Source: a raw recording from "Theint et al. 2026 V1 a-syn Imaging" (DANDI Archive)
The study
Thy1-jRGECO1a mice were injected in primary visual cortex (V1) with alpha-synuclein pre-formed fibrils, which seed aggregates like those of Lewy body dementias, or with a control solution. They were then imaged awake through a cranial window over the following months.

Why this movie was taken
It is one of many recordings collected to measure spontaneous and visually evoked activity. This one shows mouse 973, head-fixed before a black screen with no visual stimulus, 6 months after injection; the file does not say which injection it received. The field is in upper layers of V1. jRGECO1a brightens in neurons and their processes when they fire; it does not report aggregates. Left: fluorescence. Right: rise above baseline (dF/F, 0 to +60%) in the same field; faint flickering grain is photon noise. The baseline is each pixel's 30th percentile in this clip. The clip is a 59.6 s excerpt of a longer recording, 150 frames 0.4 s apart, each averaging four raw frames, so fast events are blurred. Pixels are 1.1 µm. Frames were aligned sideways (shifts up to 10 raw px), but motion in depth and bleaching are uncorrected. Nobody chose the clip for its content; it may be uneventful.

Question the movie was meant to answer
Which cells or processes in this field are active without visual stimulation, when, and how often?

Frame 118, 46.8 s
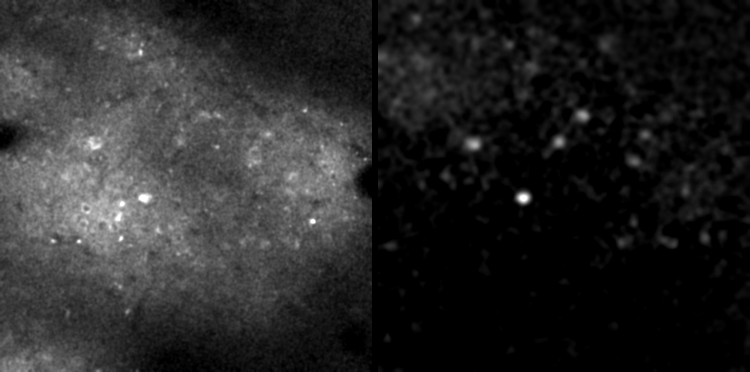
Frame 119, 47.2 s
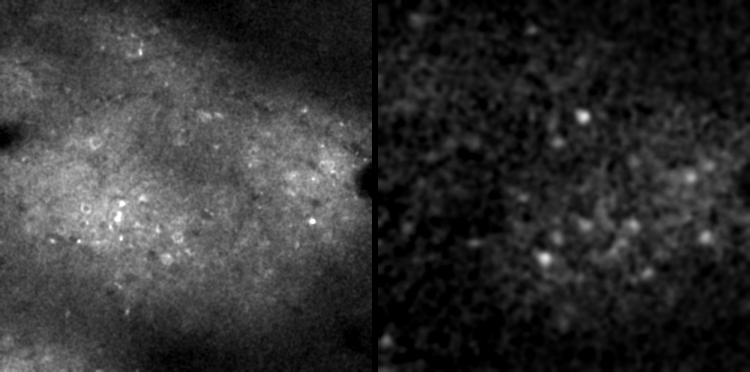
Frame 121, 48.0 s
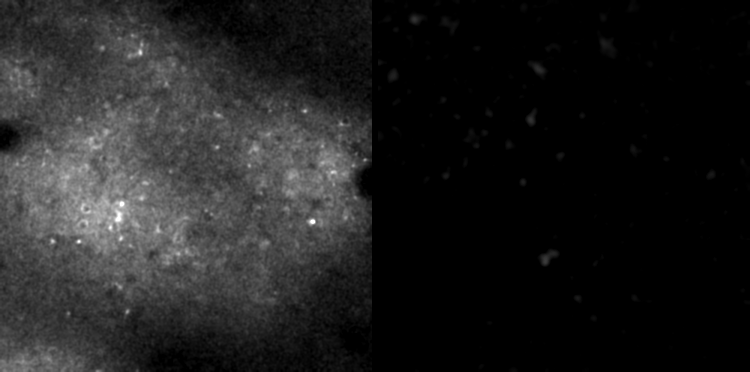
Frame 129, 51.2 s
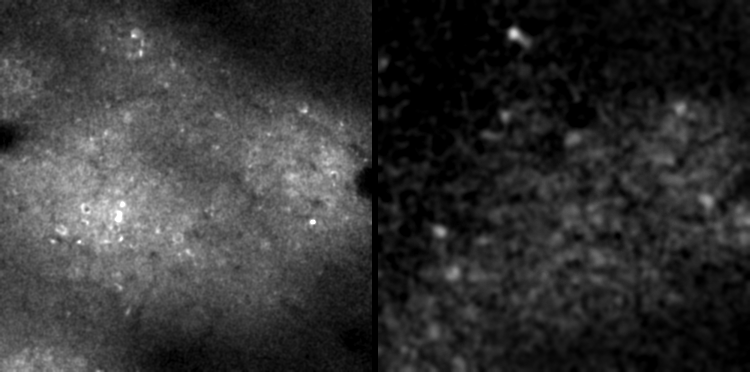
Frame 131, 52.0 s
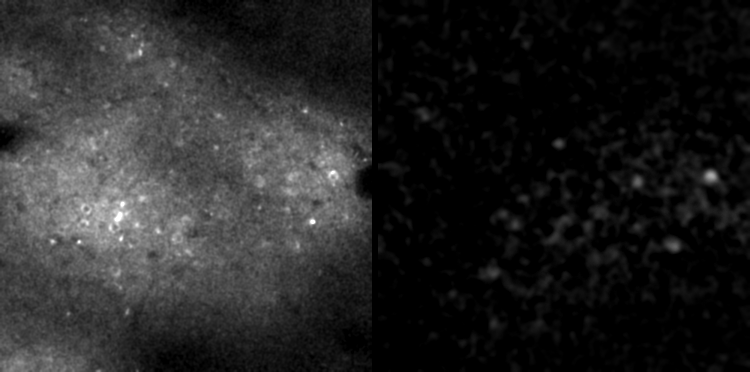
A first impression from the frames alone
The same three neurons are active together twice, about 9 s apart. Seen: at 46.8 s and again at 56.0 s the neuron beside the cluster, the central neuron and an upper-centre neuron occupy the same three positions in the dF/F view. At 56.0 s the tissue to their right is at its floor. Note 19 treated this as a single coincidence, but comparing sheets suggests it is the second occurrence. The central neuron had been largely quiet between about 4 and 46 s, so its return with the same partners is notable. The timing is not identical: the upper-centre cell peaks slightly later (47.2 s) the first time. Inference: a recurring ensemble or a shared input specific to these cells. With about 75 sites, a few repeated triplets could arise by chance, and each cell also fires without the others.

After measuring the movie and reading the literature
Three visual-cortex neurons light up together twice
In the visual cortex of an awake mouse facing a black screen, the same three neurons brightened within about a second of each other on two occasions 9 seconds apart, but one minute of recording cannot show whether they form a specific group or only coincided.

The test that would settle this, the trio's joint firing rate across the whole recording, could not be run: the clip holds 600 of 3,000 raw frames and two joint episodes.

What is seen is sound. Three of three named cells brighten in both episodes, at about 46-47 s and 56 s, at positions that agree to about a pixel. With neuropil subtracted they rise 49-72% and then 53-76%, and the result holds for 6 of 6 mask settings. The order differs: spread over 1.2 s the first time, within a frame the second. Could processing have made it? Averaging four frames blurs timing to 0.4 s, so order within episode 2 is unreadable, but it cannot create two separate events. Sideways shifts are ordinary in these frames and three static spots show no common rise. A single plane leaves depth motion incompletely tested. The excerpt matters more: two episodes in one minute may misrepresent the usual rate.

Whether the cells belong together cannot be told. Among 477,191 possible triplets, 158 co-fire in the same frame at least twice, against about 55 by circular shifts and 63 by short jitter. Such excess occurs in 5 of 5 other movies. When the number of active cells in each 1.2 s bin is also kept, 286 repeated triplets remain against 159 expected. The excess also survives in 3 of 5 other movies and not in 2. So field-wide activity does not explain every repeat; real groups or regional co-activity contribute. That weakens my preferred reading, but it does not identify this trio as one of the real groups.

For the trio itself, the evidence is mixed. It has the strongest second joint event of any triplet, matched in about 2% of circularly shifted sets. That lead is not significant under jitter (p=0.13) or after population-mean removal (p=0.12), and other triplets lead at other lag tolerances or in noise units. Outside the episodes the cells correlate weakly (0.10, p=0.08), and each also fires alone. I put coincidence at about 52% and a specific group at about 42%. The cause, including arousal or shared input, is untested.

No opened session of this mouse shows the same field (0 of 2). The source paper could not be opened. Recurring coactive groups in awake mouse V1 are established (PMC8376248), and a fibril study in somatosensory cortex found raised correlations only around whisking (PMC8643497). The injection of mouse 973 is not stated, so nothing here bears on alpha-synuclein. What remains is a confirmed observation and an unproven example of a known phenomenon.

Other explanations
1) A small group or shared input specific to these cells, about 42%. For: strongest second joint event among all triplets (p=0.017 and 0.020, circular shifts); pair correlations 0.28-0.37, 98th-99th percentile; the movie's repeated triplets exceed the rate-preserving surrogate, 286 against 159; weak held-out correlation. Against: p=0.13 under jitter and 0.12 (circular) or 0.48 (jitter) after population-mean removal; another triplet leads with same-frame or two-frame tolerance and with noise scaling; held-out p=0.08; order differs; cells also fire alone. 2) Focus or sideways motion, about 4%. Against: shifts ordinary, static spots show no common rise, a neighbour joins only once, onsets staggered in episode 1. Depth motion is not measured directly. 3) Neuropil, display or averaging artefact, about 2%. Against: bodies visible in raw fluorescence, result unchanged across 6 mask settings. 4) An effect of fibrils: untestable, since the injection is not stated and this channel does not report aggregates.

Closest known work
Nearest, opened in passages: PMC8376248 (Pérez-Ortega 2021). Same: awake mouse V1, spontaneous activity before a static screen, two-photon imaging, recurring coactive groups found with circular-shift surrogates (about 4.6 ensembles per spontaneous session, some stable to 46 days). Different: GCaMP6, multiplane layer 2/3, groups defined from many coactivations, no fibril study. What is left as new: only one more, unproven, example with jRGECO1a. PMC8643497 (opened). Same: fibril-seeded mice, awake cortical imaging, pairwise correlations against shuffles. Different: somatosensory cortex, GCaMP6s; correlations rose in fibril mice only around whisking, with no group difference when stationary. PMC9197391 and PMC11015011 were not opened (abstracts).

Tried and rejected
Single-triplet shift test (p=0.0006 to 0.03): not used as evidence because the trio was selected after seeing it. Motion as the cause: not supported. Field matching with other sessions: peaks 0.19-0.21, positive control 0.99, another mouse 0.23. Trio leadership by statistic: first with one-frame tolerance in dF/F, with or without population-mean removal; not first at 0 or 2 frames or in noise units. Fixed firing sequence: not supported. My earlier reading that field-wide co-activity alone explains the excess: weakened by the rate-preserving test in this movie and 3 of 5 others; it holds in 2 of 5 (p=0.164 and 0.098). Limits: automatic sites may include processes; the rate-preserving test ignores slow rhythms of single cells and regional activity; some a check runs used only 28-100 surrogates.

